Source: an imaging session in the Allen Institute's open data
# A still image, a changing cast of neurons: mouse visual cortex early in training

Leave a striped pattern motionless in front of a mouse, and the average activity of its primary visual cortex (V1) suggests that the cortex soon loses interest. There is a burst, and within a second the mean is back where it was. In the session described here, that average misleads. The cells that announce a new pattern fall quiet, but others take over, climbing for several seconds and staying up. Six seconds after it appears, the pattern is about as easy to read from the cortex as it was during the burst.

These cells also report where the bars lie, and that makes their code surprisingly unsteady. For vertical bars it can flip within seconds while the screen stays the same. For horizontal bars it turns slowly, so that many cells reverse their preference within the hour. Both effects look like the work of a moving eye, although no eye tracking was available to confirm it.

## The circuit and the experiment

V1 receives the retinal image through the thalamus, mainly in layer 4, and passes it to the layers above and below. Many of its neurons prefer edges of one orientation. Some also need the light and dark bars to fall on particular parts of their receptive field, a property called phase sensitivity. Drifting gratings sweep through all phases, whereas a grating that stands still holds one phase in place.

The Allen Institute imaged one five-month-old female mouse in which excitatory and inhibitory neurons alike made the calcium indicator jGCaMP8s, tethered to ribosomes to concentrate it in cell bodies. Eight planes, 400 µm wide and nominally 52 to 313 µm deep, were each sampled 10.7 times a second. They held 3,551 neurons after removal of 56 likely duplicates. Activity is given as ΔF/F, the percentage rise in fluorescence over a cell's baseline.

The mouse was at an early stage of learning to lick for water within a second of a change in the picture. Premature licks postponed the change, and 28 changes came with a free drop. For an hour, vertical and horizontal gratings alternated with no gap, 357 times, each staying for a median of 8.3 s and at most 39 s. Each orientation came in two versions, one turned 180° from the other, which should leave the orientation the same and move the bars. Five minutes of grey screen came before and after, and a short repeated film ended the session.

The mouse ran for 76% of the task. It answered 18 of 20 scored changes in the first five minutes, but only 6 of 111 in the last twenty. Most of what follows therefore describes an active animal that had largely stopped working for water.

## 1. Fading cells hand the image to building cells

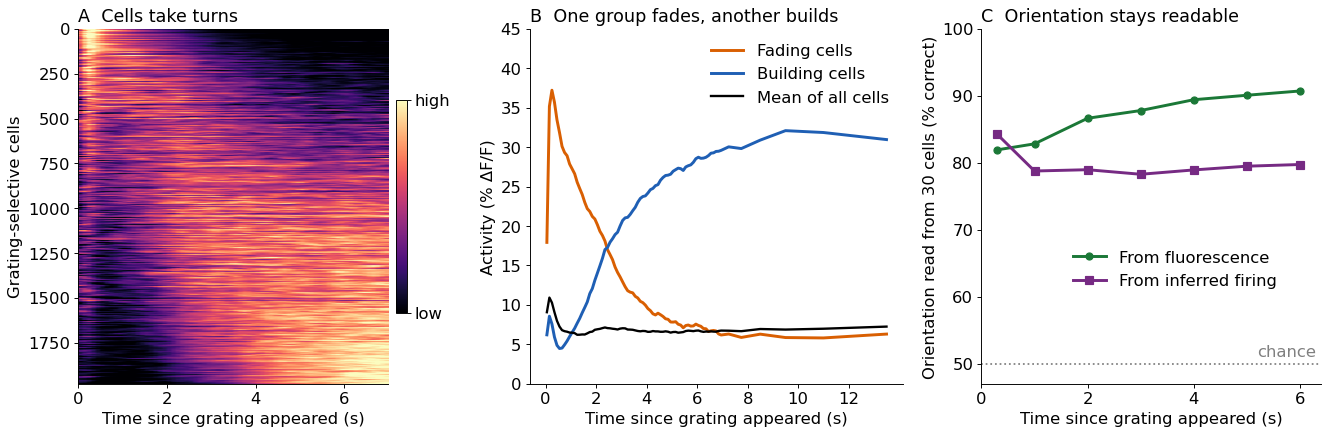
Each change lifted mean activity from about 7% to 11% for a fraction of a second. After that, the mean was only about one percentage point above its level in the nearest grey period. Beneath this flat mean, cells took turns (panels A and B, with cells ordered and grouped on half of the presentations and shown on the other half).

At one end of a continuum, about 520 cells, 15% of the population, faded. With their preferred grating they peaked at 37% after 0.2 s, dropped to about half of that by 2 s, and were at 7% by 6 s. At the other end, about 690 cells, 19%, built up; judged by firing inferred from the calcium transients, the two groups were about equal in size. Building cells averaged under 6% in the first second, overtook the fading cells at about 2.5 s, and reached 28% at 6 s and 32% at 10 s. They reached only 7% with the other version of the same orientation. With the other orientation they sat at 3%, below their level on grey, so their climb is no general anticipation of the next reward.

The handover changes the code. The pattern of cells separating vertical from horizontal at 1 s correlated only 0.38 with the pattern at 6 s, although each repeated across trials at above 0.9. Yet orientation stayed readable (panel C). The fluorescence of thirty random cells, read for half a second, gave it correctly on 82% of held-out trials just after a change and on 91% at 6 s. Leftover calcium from the previous grating handicaps the early figure, and inferred firing showed no such gain, giving 84% and 80%. The whole population named all 42 gratings that were still on the screen after 15 s.

Activity was equally concentrated throughout. In a typical half second, about 3% of cells supplied half of the inferred firing, whether during the burst, late in a grating or on grey. A standing grating mainly decides which cells those are.

The climb is unlikely to be just accumulating indicator signal, because inferred firing also doubled. It was absent from the tissue surrounding the cells, and it occurred without licking and when the mouse stood still.

Other work offers a mechanism. With drifting gratings, about as many V1 pyramidal cells gain sensitivity over seconds as lose it, depending on their balance of inhibition from parvalbumin and somatostatin interneurons (Heintz and colleagues, 2022, Nature Communications). A gradual release from inhibition could likewise lift the building cells here. Because the orientations always alternated, recovery from suppression by the preceding grating could also contribute.

## 2. A vanished grating leaves a negative image

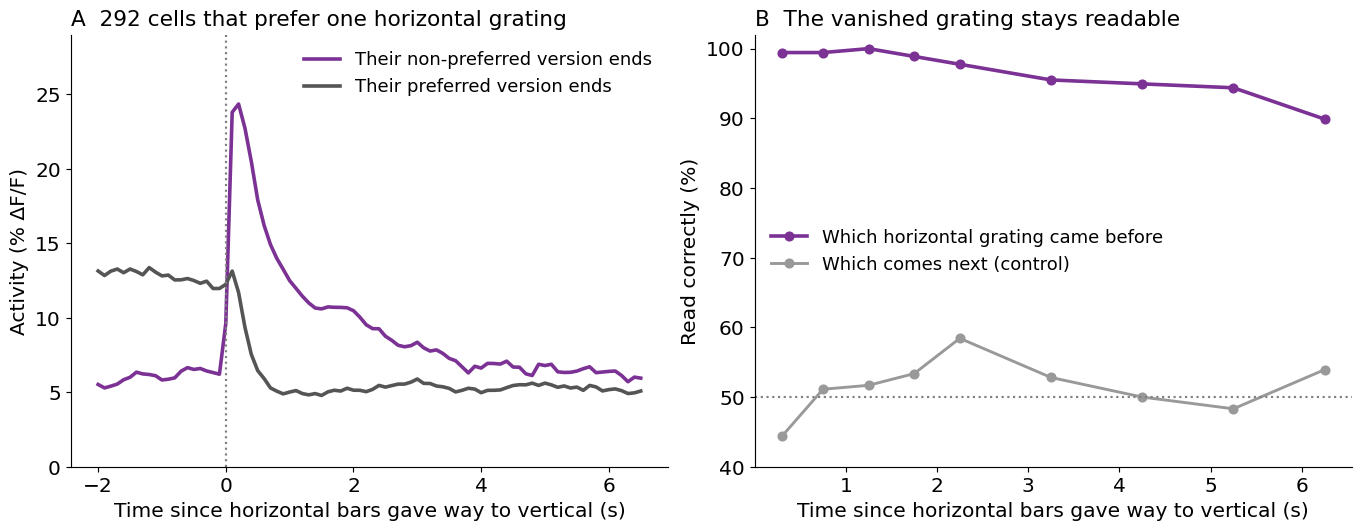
When horizontal bars gave way to vertical ones, some cells briefly behaved as if the other horizontal version had appeared. Among 292 cells with a strong early preference for one horizontal version, activity averaged 21% in the half second after their non-preferred version ended, against 9% when their preferred version ended (panel A). The real appearance of their preferred version drove them to 39%.

The reversal lasted. Among 690 cells with a strong late preference, activity 3 to 6 s into the vertical grating was 7.9% after the non-preferred version and 4.1% after the preferred one. In each set, 73% of cells showed this reversed order. Lingering calcium would give the opposite sign.

The population therefore carried two pictures at once. It identified the previous horizontal version on 99% of trials during the first two seconds and on 90% at 6 s (panel B), and still on 35 of 44 trials at 10 s. It could not predict the next version, which argues against slow drift as the source. The trace at 1 to 3 s was slightly stronger when the old grating had stayed longer (rank correlation about 0.2).

This is what a negative afterimage should look like. Patches of retina that have adapted to a dark bar respond as if to light when the bar goes, and the reverse holds under a bright bar. Phase-sensitive cortical cells would inherit a grating with light and dark exchanged. Adaptation in thalamus or cortex could also produce it, and nothing here shows what the mouse perceived.

## 3. The code for vertical bars flips while the screen stays still

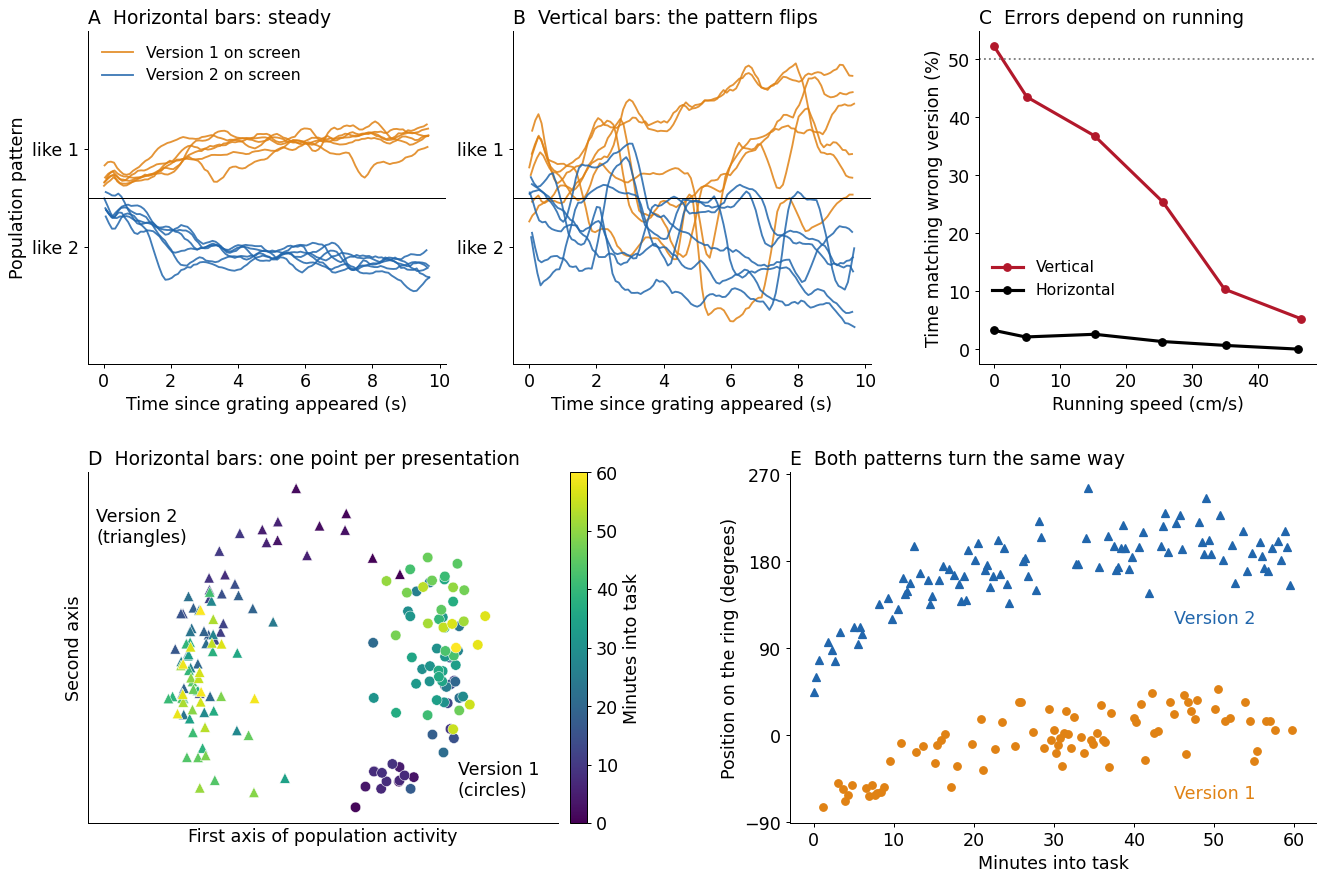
The two horizontal versions recruited very different cells. Late in a presentation, 18% of all neurons separated them by more than one standard deviation of their trial-to-trial variation. Only 2.5% did so for the two vertical versions.

Single presentations show why (panels A and B, six examples of each version, each panel scaled to the gap between its two average patterns). Under horizontal bars the population settled into the appropriate pattern and stayed there, resembling the wrong version only 1.3% of the time. Under vertical bars it resembled the wrong version 25% of the time. In 55 of 179 vertical presentations it spent about half a second or more clearly in each of the two patterns. That happened in none of the 179 horizontal presentations. The swings between the vertical patterns were nearly three times larger with vertical bars on the screen than with horizontal ones, so they are more than background noise.

Locomotion mattered greatly (panel C). The vertical pattern was wrong 5% of the time at speeds above 40 cm/s and 52% of the time at rest. The resting cortex had not simply stopped seeing. Its horizontal pattern was wrong only about 3% of the time, and a different pattern, particular to rest, still told the vertical versions apart about three times in four.

Head-fixed mice are known to make rapid eye movements, mostly horizontal and typically of 10 to 20° (Meyer and colleagues, 2020, Current Biology). A sideways movement slides the eye along horizontal bars and changes little. The same movement across vertical bars can put dark where light was. The best guess is that the cells faithfully report the retinal image, and that this mouse held a more consistent gaze when running fast and a different one at rest. In keeping with this, vertical gratings left a less readable afterimage, identified on 69 to 78% of trials.

## 4. The code for horizontal bars turns over the hour

Although steady over seconds, the horizontal code changed over minutes. The pattern separating the two versions in the first ten minutes correlated just 0.11 with that in the last twenty. Of 781 cells with a significant preference in both periods, 41% had reversed it. Later the code was stable: between minutes 30 to 40 and the last twenty minutes, only one of 1,015 such cells reversed. The pattern for orientation survived the whole hour far better, with a correlation of 0.80.

The change had an orderly shape. On the two main axes of population activity, the horizontal presentations lie around a ring, with the two versions on roughly opposite sides (panel D). Both moved around the ring in the same direction, one by about 70° and the other by about 100°, fastest in the first quarter of an hour (panel E). Cells that gained response to one version tended to lose response to the other. The two sets of changes correlated at −0.53, whereas shuffled trial orders mostly fell between −0.19 and 0.22, and the sign was negative at all eight depths.

Bleaching, fatigue or a shift of focus should move a cell's two responses together, and the focal planes drifted by 3 µm at most. Running speed was similar early and late. The turn coincided with the mouse's loss of interest in the task, but it also appeared in trials without licks, and late rewarded trials did not reverse it.

A ring is what phase-sensitive cells should produce as a periodic pattern slides across them. The best guess is that the retinal image crept vertically by roughly a quarter of a grating cycle as the eye's resting position changed. Plasticity is not excluded. Behavioural state is already known to contribute to apparent drift in visual codes (Sadeh and Clopath, 2022, eLife), and here a change that could pass for rapid learning may need no altered synapses.

## 5. A middle plane leads, and the deepest cells hold the image best

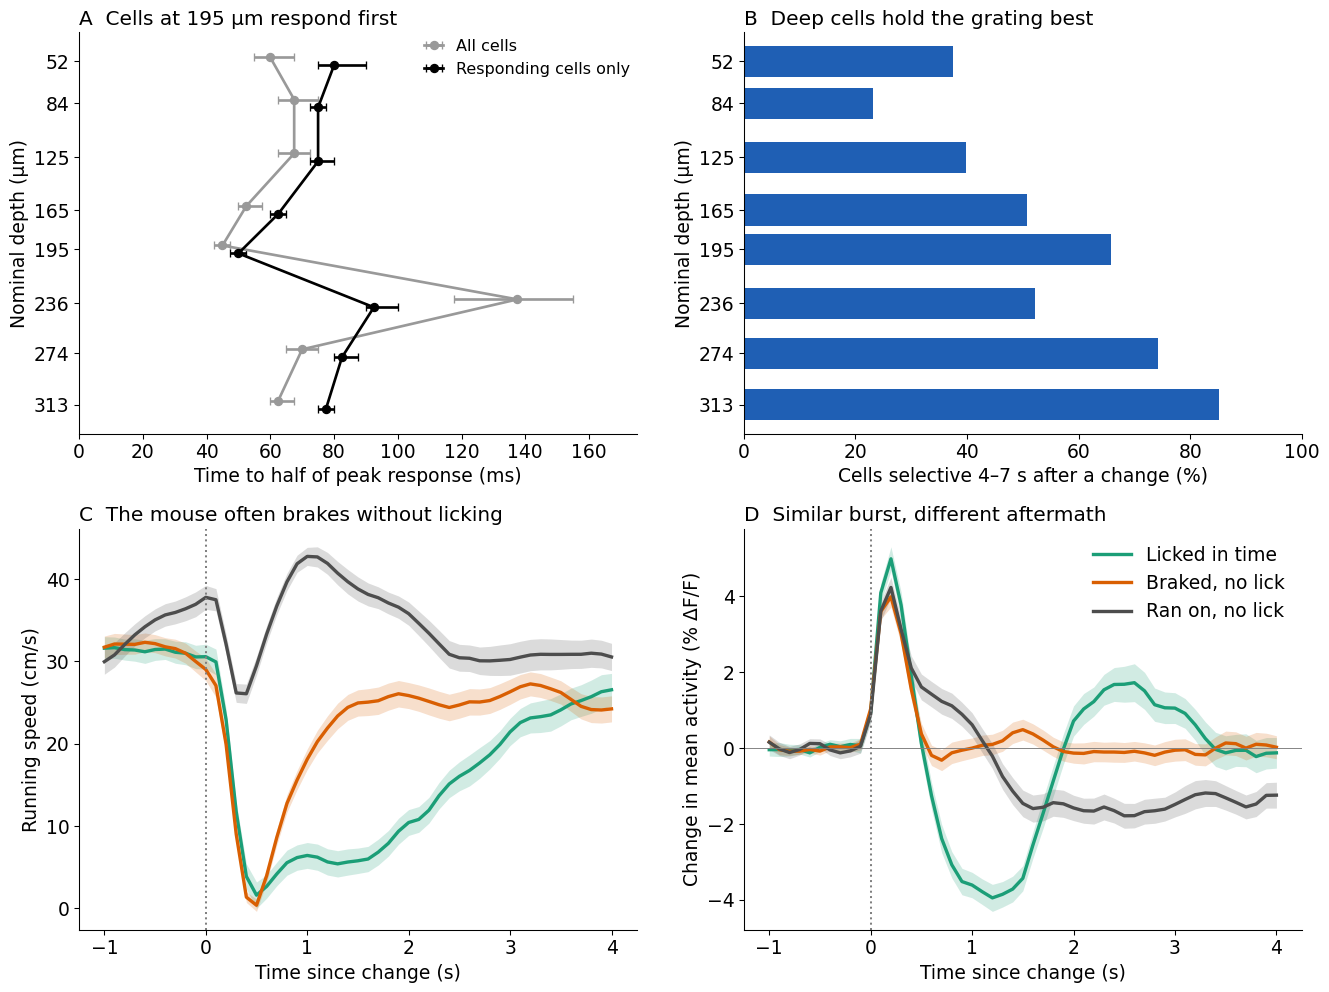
Cells at 195 µm responded first, reaching half of their mean peak about 45 ms after a change (panel A). Those at 165 µm followed at 55 ms, and most other planes at 60 to 70 ms. The absolute times are uncertain by about 20 ms, but the lead held for both orientations and in both halves of the session, and over most planes during the film.

Just beneath the fastest plane lay the slowest. The mean at 236 µm needed about 140 ms, but that exaggerates the delay. Its responding cells took about 95 ms, against 50 ms at 195 µm and 75 to 85 ms in most other planes. A plane imaged at the same instants was faster, so a clock error is unlikely, and the 236 µm plane was again among the slowest during the film.

Sustained selectivity broadly grew with depth (panel B). Grating identity explained more than a tenth of the late trial-to-trial variance in 54% of all cells, ranging from 22% at 84 µm to 84% at 313 µm. With shuffled labels, essentially no cell passed. Twenty cells read orientation with 75% accuracy at 84 µm and over 97% at 313 µm. Reliable responses to the film rose similarly, from 38% to 88% of cells. Responsiveness is known to increase with depth in mouse V1 (O'Herron and colleagues, 2020, eNeuro).

Cells from 84 to 236 µm were about 11 µm across and were most densely packed at 195 and 236 µm, while the two deepest planes held larger ones of nearly 13 µm. An early response in densely packed cells above larger ones resembles thalamic input arriving in layer 4, above layer 5. The nominal depths are too shallow for those layers, however, so the assignment is a guess.

The sparse top plane may have a character of its own. When the gratings finally gave way to grey, 12 of its 73 cells (16%) stayed markedly more active than they had been during the task, against 2 to 6% in deeper planes. This was a single occasion, on which the mouse also sprinted and licked. Superficial VIP interneurons, which running excites and high contrast suppresses (Millman and colleagues, 2020, eLife), are candidates, but cell types were not identified.

## 6. The cortex kept signalling changes that the mouse no longer answered

A missed change was often a noticed one. On 185 changes that found the mouse running and drew no lick, it cut its speed by more than half on 57% (panel C). It did so at only 15% of arbitrary moments, but at 10 of 35 scheduled sham changes (29%), so some braking may have been anticipation. The slowing was half complete by 0.23 s, well before the typical successful lick at 0.74 s. Changes to vertical bars stopped the mouse twice as often as changes to horizontal bars, 76% against 37%.

Braking without licking waned from 89% to 59% to 34% over successive thirds of the hour, ending near the sham rate. The cortical burst during running barely changed, measuring 4.4, 4.0 and 4.1 percentage points. It was the same size whether the mouse braked or ran on, and the population detected 238 of the 245 changes that drew no lick, with under 1% false alarms. The burst was slightly larger before successful licks, 4.8 points, but the difference was not significant against nearby misses. Running mattered much more: when the mouse was standing still, the burst was only 1.3 points.

The failure to respond therefore probably arose beyond these cells, perhaps in circuits that weigh thirst and turn a visual event into an action. After the first twenty minutes, even free water drew a prompt lick on only 7 of 18 occasions.

## 7. Answering a change briefly quietens the cortex

Successful trials parted from the others after about 0.6 s, around the first lick (panel D). Between 0.8 and 1.6 s, mean activity fell from 6.4% to 2.6%, and inferred firing fell by a quarter to a third. Compared with trials of braking alone, 14% of cells were significantly suppressed and 1% were excited. Mean activity fell at every depth, yet orientation remained readable on every such trial.

Stopping explains only part of this 3.8-point dip, since comparably long stops without a lick lowered activity by 1.0 point. Licking bouts away from any change lowered it by just 0.3, although those of three or more licks reached 1.4. Water may not be needed, because eight trials with licks outside the rewarded window showed a dip of 3.5 points. The dip also shrank, from 4.3 points in the first twenty minutes to 2.3 afterwards, when the mouse licked less and slowed less.

One guess is that committing to drink briefly lowers cortical gain, through local inhibition or neuromodulation. A squint or small brain movement during vigorous licking could produce something similar and cannot be excluded.

## What this session adds

In this one mouse, V1 held a motionless image for many seconds with little extra total activity, as some cells took over from others, and it kept a negative of the image before. The report of orientation was dependable all hour, whatever the animal did with it. The report of bar position was precise but shifted, in the ways expected of a code tied to the retina. The eye was filmed, and tracking it would test that reading directly: each flip should coincide with a sideways movement, and the slow turn with a vertical one.

